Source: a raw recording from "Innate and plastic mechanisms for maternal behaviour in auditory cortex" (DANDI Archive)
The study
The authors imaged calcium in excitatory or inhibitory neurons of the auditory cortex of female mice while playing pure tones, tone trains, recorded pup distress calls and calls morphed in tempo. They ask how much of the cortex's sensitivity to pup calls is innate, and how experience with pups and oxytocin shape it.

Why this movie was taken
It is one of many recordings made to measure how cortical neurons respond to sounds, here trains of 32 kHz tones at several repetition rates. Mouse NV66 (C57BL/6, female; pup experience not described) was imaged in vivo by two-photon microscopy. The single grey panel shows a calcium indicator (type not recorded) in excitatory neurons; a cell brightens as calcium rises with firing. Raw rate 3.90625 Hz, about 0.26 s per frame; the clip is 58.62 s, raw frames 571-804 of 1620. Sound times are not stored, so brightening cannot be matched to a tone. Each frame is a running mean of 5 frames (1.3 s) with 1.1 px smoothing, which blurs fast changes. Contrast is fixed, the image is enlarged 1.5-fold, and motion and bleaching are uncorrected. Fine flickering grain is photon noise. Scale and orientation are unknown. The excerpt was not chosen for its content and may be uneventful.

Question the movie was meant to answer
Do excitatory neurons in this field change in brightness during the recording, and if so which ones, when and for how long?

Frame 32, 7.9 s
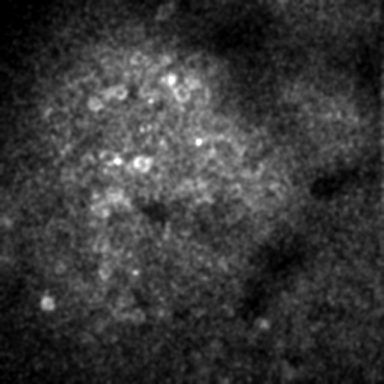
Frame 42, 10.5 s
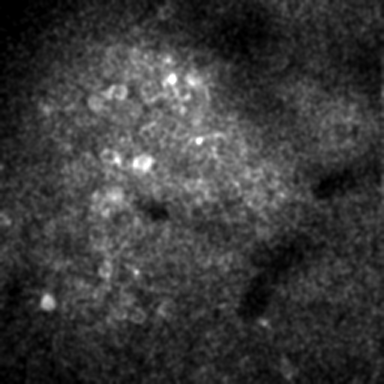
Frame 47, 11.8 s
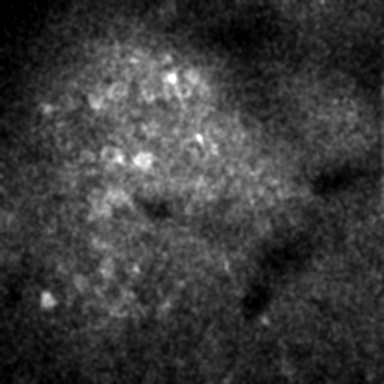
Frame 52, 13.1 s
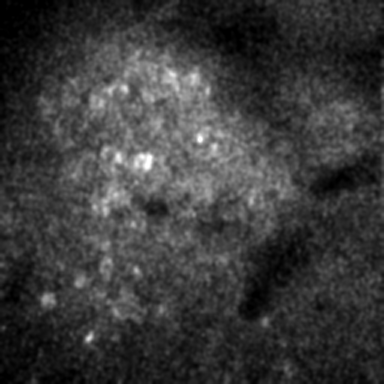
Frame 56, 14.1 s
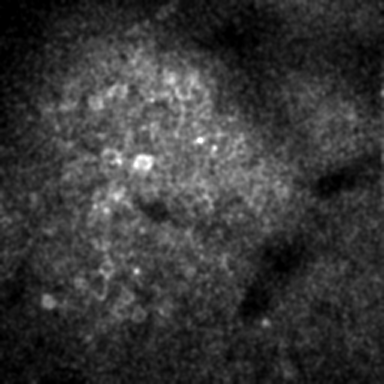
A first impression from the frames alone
Shared calcium episodes recur about every 10 s. Seen in frames and notes: the isolated neuron is raised near 8, 18.4, 28.7, 38.9, 48.1 and 58 s, and low or falling between most of these, for example near 23, 33 and 43.5 s. The notes treat the peaks as irregular bursts, but one peak in each group gives spacings of about 9-10.5 s. Established: arousal, vasomotion and slow cortical excitability can fluctuate near 0.1 Hz, and sound protocols often repeat at fixed intervals. Inference: the set may follow either the (unrecorded) trial interval or an internal slow rhythm. Caution: there are only six cycles, chosen after the fact, and extra peaks near 10.8, 26, 33.8 and 52.3 s do not fit a simple clock.

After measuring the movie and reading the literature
Four cells brighten together on sound-trial clock
Four scattered cells in one mouse's auditory cortex brighten and dim together in all three recordings of that field; their roughly 10-second rhythm in this clip probably comes from the timing of the sound trials, but their togetherness does not depend on it.

The first reader saw a lower-left neuron brighten about every 10 s together with two other bodies, and asked whether this followed the sound protocol or an internal slow rhythm. Sound times, pupil, running and cell identity are not stored, so cause cannot be tested directly.

The sharing is real. After registration and local background subtraction, the lower-left cell picks out three other bodies, at r 0.73-0.78 and zero lag. All six pairs correlate (mean 0.74); 2 of 76 other regions exceed r 0.5. The left-side member is at (47,112); the body at the image edge fires once and does not belong. The same four move together in the pure-tone and 11 kHz recordings of this field (mean r 0.74 and 0.59), though in 11 kHz only three pass the r > 0.55 clique test.

The 10 s spacing is weak by itself: only one of six intervals between group peaks is near 10 s, and the lower-left cell alone gives no significant autocorrelation peak. The other movies decide. Cells outside the group show excess variance at 39.5-40.5 raw frames, about 10.24 s, in four of four tone-train recordings (p 0.050 in this one, 0.010, 0.003, 0.003) and in neither of two others. The four cells have nearly the same 40-frame profile in both train recordings (r 0.89), and a profile from two other mice fits them in both, not in pure tones. File length and session name suit 40 trials of 40 frames. I infer the trial interval. Against it, the best-locked cells share a phase clearly only in EV56 (9 of 10) and weakly in NV66 11 kHz; in EV62 and in this movie's other cells they do not (p 0.45, 0.81).

The trial clock is not the whole story. Removing the average cycle leaves mean r 0.61, 0.60 and 0.76 in the three movies; also removing image motion and field brightness leaves 0.44, 0.53 and 0.56, still above chance, though narrowly in this clip. The group follows image-motion speed in two of three movies. Movement or arousal is a plausible second drive, untested. All four bodies have filled centres, unlike five chosen neighbours, which would suit one interneuron kind, but the record calls the cells excitatory.

Frame averaging smooths traces but cannot select four distant cells or make a 40-frame period; matched surrogates allow for it.

The source paper could not be opened. The nearest known result opened is PMC9279161: same-type V1 interneurons correlate with each other and with state. The period is probably ordinary trial structure. What is left is one persistent four-cell group in one mouse, a new case of a known kind.

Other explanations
1. Internal ~0.1 Hz rhythm (arousal, vasomotion) sets the period: about 12%. For: weak phase agreement among other cells. Against: 0 of 2 non-train movies show it, including the same cells in pure tones; 4 of 4 train movies have the same period.
2. Chance from picking peaks afterwards: about 10% for the main clip's own period. For: lower-left acf p 0.53, other cells p 0.050. Against: folded group p 0.001 and the other train movies.
3. Brain motion, focus or field brightness makes the four change together: about 5%. For: correlations with motion and field mean; in the main movie regressing out cycle, motion and field lowers r from 0.74 to 0.44, near the null's 0.41. Against: still above the null in 3 of 3 movies; only 4 of about 80 regions join.
4. Light shared between the close pair (170,79)/(166,57), 22 enlarged px apart: possible for that pair. The other 5 pairs keep mean r 0.74.
5. The four are one interneuron kind labelled by a non-specific indicator: about 30%. For: 4 of 4 have filled centres (centre/ring 1.19-1.50), against 0.62-0.97 in 5 of 5 neighbours chosen by eye. Against: the record says excitatory; strong expression or focal depth can also fill a nucleus; identity untested.

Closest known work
Nearest: PMC9279161 (opened, passages): mouse V1, pan-neuronal GCaMP; interneurons of the same subclass or subtype correlate more with each other, and Vip and Sncg cells rise with running. Same: sparse group with a shared, state-like signal. Differs: V1, identified types, measured running and pupil. Left as new: only one unidentified four-cell case in auditory cortex, across three sound protocols.
PMC9683790 (opened, passages): VIP cells, including auditory cortex, respond synchronously to reward and punishment, with few cue responses. Differs: reinforcers, identified cells.
PMC6968873 (opened, passages): spontaneous correlations in mouse auditory cortex keep a stable core over days. Same: stable correlated subset. Differs: silence, days, no sound-locked part.
PMC6751373 (opened, passages): movement and VIP activation alter auditory-cortex coding. Differs: electrophysiology, no ensemble.
PMC8387235 (opened, passages): related maternal-behaviour study; not evidence for the indicator used here.

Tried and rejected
Spectral peak as proof of rhythm: weak (lower-left p 0.22, group p 0.036). Mean trace of all regions as trial signal: periods scatter. Common phase of locked cells across train movies: supported in EV56, weak in NV66 11 kHz, fails in EV62 and the main movie; my first wording, that EV62 cells mostly share the EV56 phase, is withdrawn. Image-edge body as member: rejected. Motion or field brightness as the whole cause: rejected. Specific to NV66: no; EV56 and EV62 also have four-cell cliques at r 0.70, with sparser traces (skew 1.1-3.4), untested for sound-locking; the pup-call movie reaches only 2.
Seeding on the lower-left cell in the other two movies also returned spots above r 0.6 outside the four: 2 in pure tones, 3 in 11 kHz.

Could processing produce it? The 5-frame mean and smoothing slow and smooth traces and raise chance correlation; surrogates with the same averaging and circular shifts allow for that, and neither joins distant cells selectively. Averaging cannot create a 40-frame period. Saturation clips 1,120 of 38,870 pixel values at (170,79) and none at the other three, which would lower correlation. The excerpt holds under six cycles, too few for a firm period.

